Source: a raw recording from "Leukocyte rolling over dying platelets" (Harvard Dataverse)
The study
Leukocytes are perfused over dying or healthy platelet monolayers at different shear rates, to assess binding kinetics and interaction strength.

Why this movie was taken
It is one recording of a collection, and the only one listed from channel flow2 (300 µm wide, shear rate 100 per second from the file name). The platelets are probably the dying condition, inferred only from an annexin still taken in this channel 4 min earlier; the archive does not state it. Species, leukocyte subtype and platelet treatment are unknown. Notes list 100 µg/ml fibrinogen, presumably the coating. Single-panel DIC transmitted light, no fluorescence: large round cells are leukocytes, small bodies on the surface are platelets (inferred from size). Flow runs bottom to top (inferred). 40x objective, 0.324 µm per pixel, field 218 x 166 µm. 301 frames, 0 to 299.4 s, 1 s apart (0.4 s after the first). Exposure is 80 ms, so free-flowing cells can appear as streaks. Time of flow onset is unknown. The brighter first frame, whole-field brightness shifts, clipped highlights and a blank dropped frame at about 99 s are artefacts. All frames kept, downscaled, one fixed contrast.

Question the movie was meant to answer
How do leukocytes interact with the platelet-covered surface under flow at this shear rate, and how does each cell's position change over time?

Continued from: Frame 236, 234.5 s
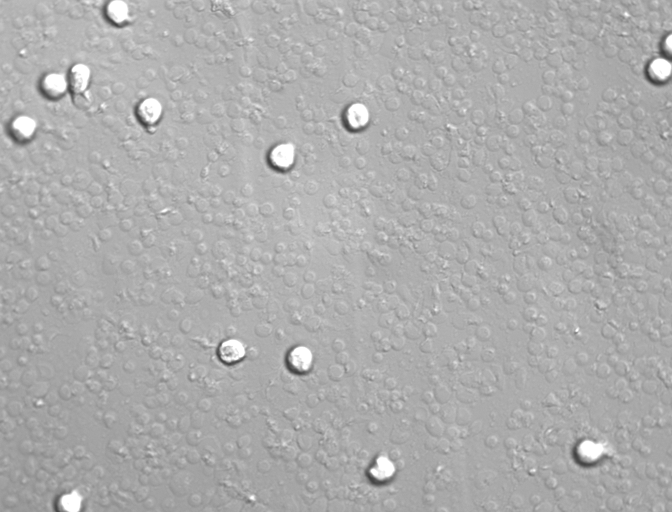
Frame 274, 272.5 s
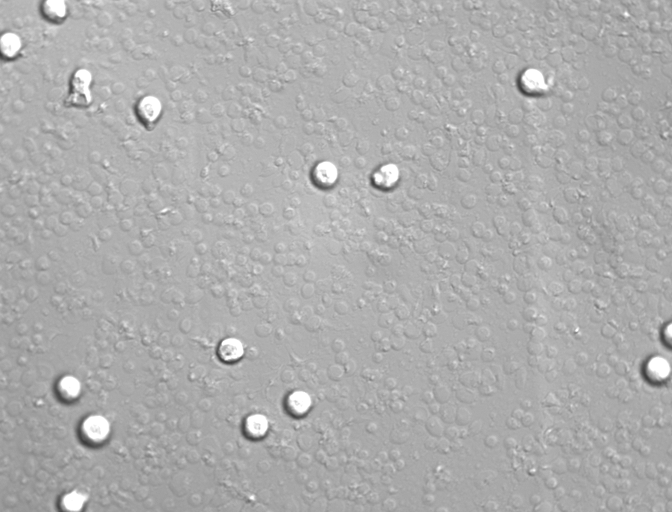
Leukocyte supply picks up again. After falling from 14 to 11 by 259.5 s as rollers exit, the count recovers to 15 as pairs enter from upstream, supporting a fluctuating supply over a floor that still captures. The last two newcomers sit about 27 and 40 µm inside the field within 6 s, so they were captured inside it or rolled in fast.

The downstream-held leukocyte continues to advance against the flow, by about 2 µm more in 38 s, while its upstream process broadens and forks. Its body has now moved about 5 µm upstream since 181 s at a nearly constant pace, which supports slow crawling on several anchored points better than passive stretching or recoil.

One roller with a projection covers about 120 µm at 2–4 µm/s, drifting nearly 20 µm sideways away from it. The projection stays on one flank while swinging upstream and downstream, as if near the rolling axle; this asymmetry may steer the cell. Another roller catches a slower one, comes close, then separates, again arguing against strong leukocyte–leukocyte bonds.

Two cells nearly stop close to the downstream edge. The teardrop-shaped cell and the long-held leukocyte remain arrested.

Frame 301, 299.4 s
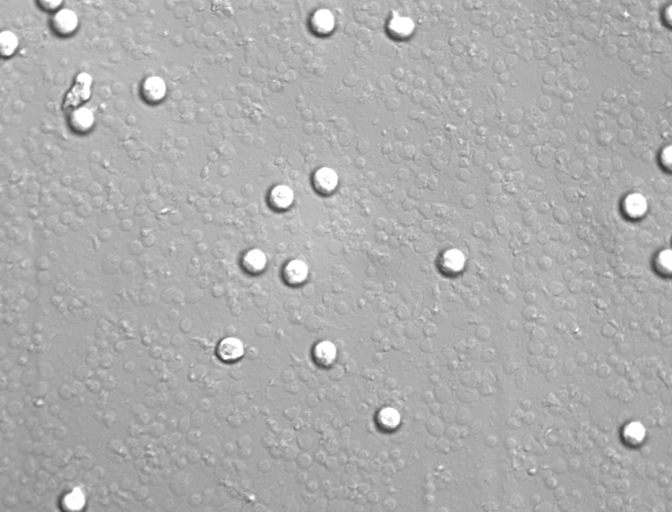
A renewed supply of leukocytes meets a platelet floor that still captures them: the count rises from 15 to 22, including partial cells. Most roll at about 1–6 µm/s. A larger roller covers about 50 µm in 5 s, nearly stops around 281–283 s some 20 µm upstream of the downstream-held leukocyte, then runs along that cell's flank and away downstream within a few seconds, without dislodging it or being caught.

Arrest remains graded and reversible. The teardrop-shaped cell creeps from about 285 s, then slips about 4 µm in the last 4 s and rounds up as its upstream point disappears. This fits loss of a load-bearing tether, though a detached platelet is possible. Two central rollers touch near 290 s, then part until their centres are about 15 µm apart, so any bond between them is weak.

The downstream-held leukocyte's forked process becomes a granular, slanting lobe while its body creeps about 1 µm farther upstream. It is slower than before but still moving against drag, consistent with continued crawling. The long-held leukocyte stays put to the end, as does one near the upstream edge. At this shear, rolling dominates, with arrest lasting from seconds to minutes; bond identity and platelet state remain untested.

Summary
Leukocytes carried over a platelet floor form short-lived adhesive bonds that take up most of the drag. They mostly roll in steps: load-bearing bonds fail, the cell lurches, and new bonds slow it. Selectin–PSGL-1 bonds for rolling and integrin bonds for arrest are likely from other work, but were not tested here.

At 0 s two leukocytes were present. One left in uneven steps by 12 s; the other slipped about 10 µm after 20 s, then held nearly in place to the end. A wave of cells arrived from 52 s, raising the count to about 25 by 121.8 s. Rollers typically averaged 1–5 µm/s, but in about half of all one-second steps a cell moved less than 1 µm and in about a tenth more than 5 µm, with rare jumps near 30 µm. The count fell to about 19 by 148.7 s, 14 by 234.5 s and 11 by 259.5 s, then recovered to 22 at 299.4 s. Changing cell supply probably explains this, since the platelet layer stayed anchored and newcomers still slowed. Some arrests ended after tens of seconds, while three cells stayed bound for minutes. One of these crept steadily against the flow.

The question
The movie answers the question partly. It shows clearly that, at this shear, most leukocytes roll intermittently and a minority arrest. Positions advance downstream in steps, with sideways detours around slower cells. Frames from 115.8 to 180.6 s show this best; 0 to 76.8 s show the first roller, the temporary arrest and the wave. Comparing 76.8 with 299.4 s shows the long-held cell still in place, and 181 with 299.4 s shows the upstream creep.

Capture is seen less well: several cells first appear tens of micrometres inside the field, but 1 s sampling misses first contact and the fastest jumps. Bond lifetime, interaction strength and capture efficiency cannot be judged without force measurements and cell-supply counts. Two same-shear recordings over spread, presumably healthy, platelets show mostly one to four leukocytes at a time, with little movement, but unknown supply prevents a conclusion about platelet death.

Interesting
1. The downstream-held leukocyte, arrested from about 119 s, grows an upstream process (a knob by about 142 s, longer by 162 s), elongates, and moves its whole body about 8 µm against the flow by 299.4 s, at roughly 3 µm/min. The movement is certain; active crawling is the likeliest cause, because drag opposes it and recoil should fade. The long-held cell also drew up about 3 µm upstream, mostly between 77 and 142 s. Test with F-actin labelling and myosin, LFA-1 or Mac-1 inhibition.

2. Many rollers carry knobs that swing between upstream and downstream sides over roughly half a turn's travel; one such cell drifts nearly 20 µm sideways. Attached platelets or fragments could make rolling asymmetric. Rotation is moderately certain; the knobs' identity is unknown. Test with a platelet CD41 label, a leukocyte membrane dye and knob-free controls.

3. At 128.7–129.7 s about half of the leukocytes slip more than 3 µm together, more than independent slipping predicts, while firmly held cells stay. A small flow fluctuation may have exposed differences in bond strength. Confidence is low to moderate, because frame timing may be uneven and other apparent coincidences, as at 173.7–174.7 s, do not exceed chance. Test with tracer beads, recorded timestamps and imposed flow pulses, with and without P-selectin blockade.

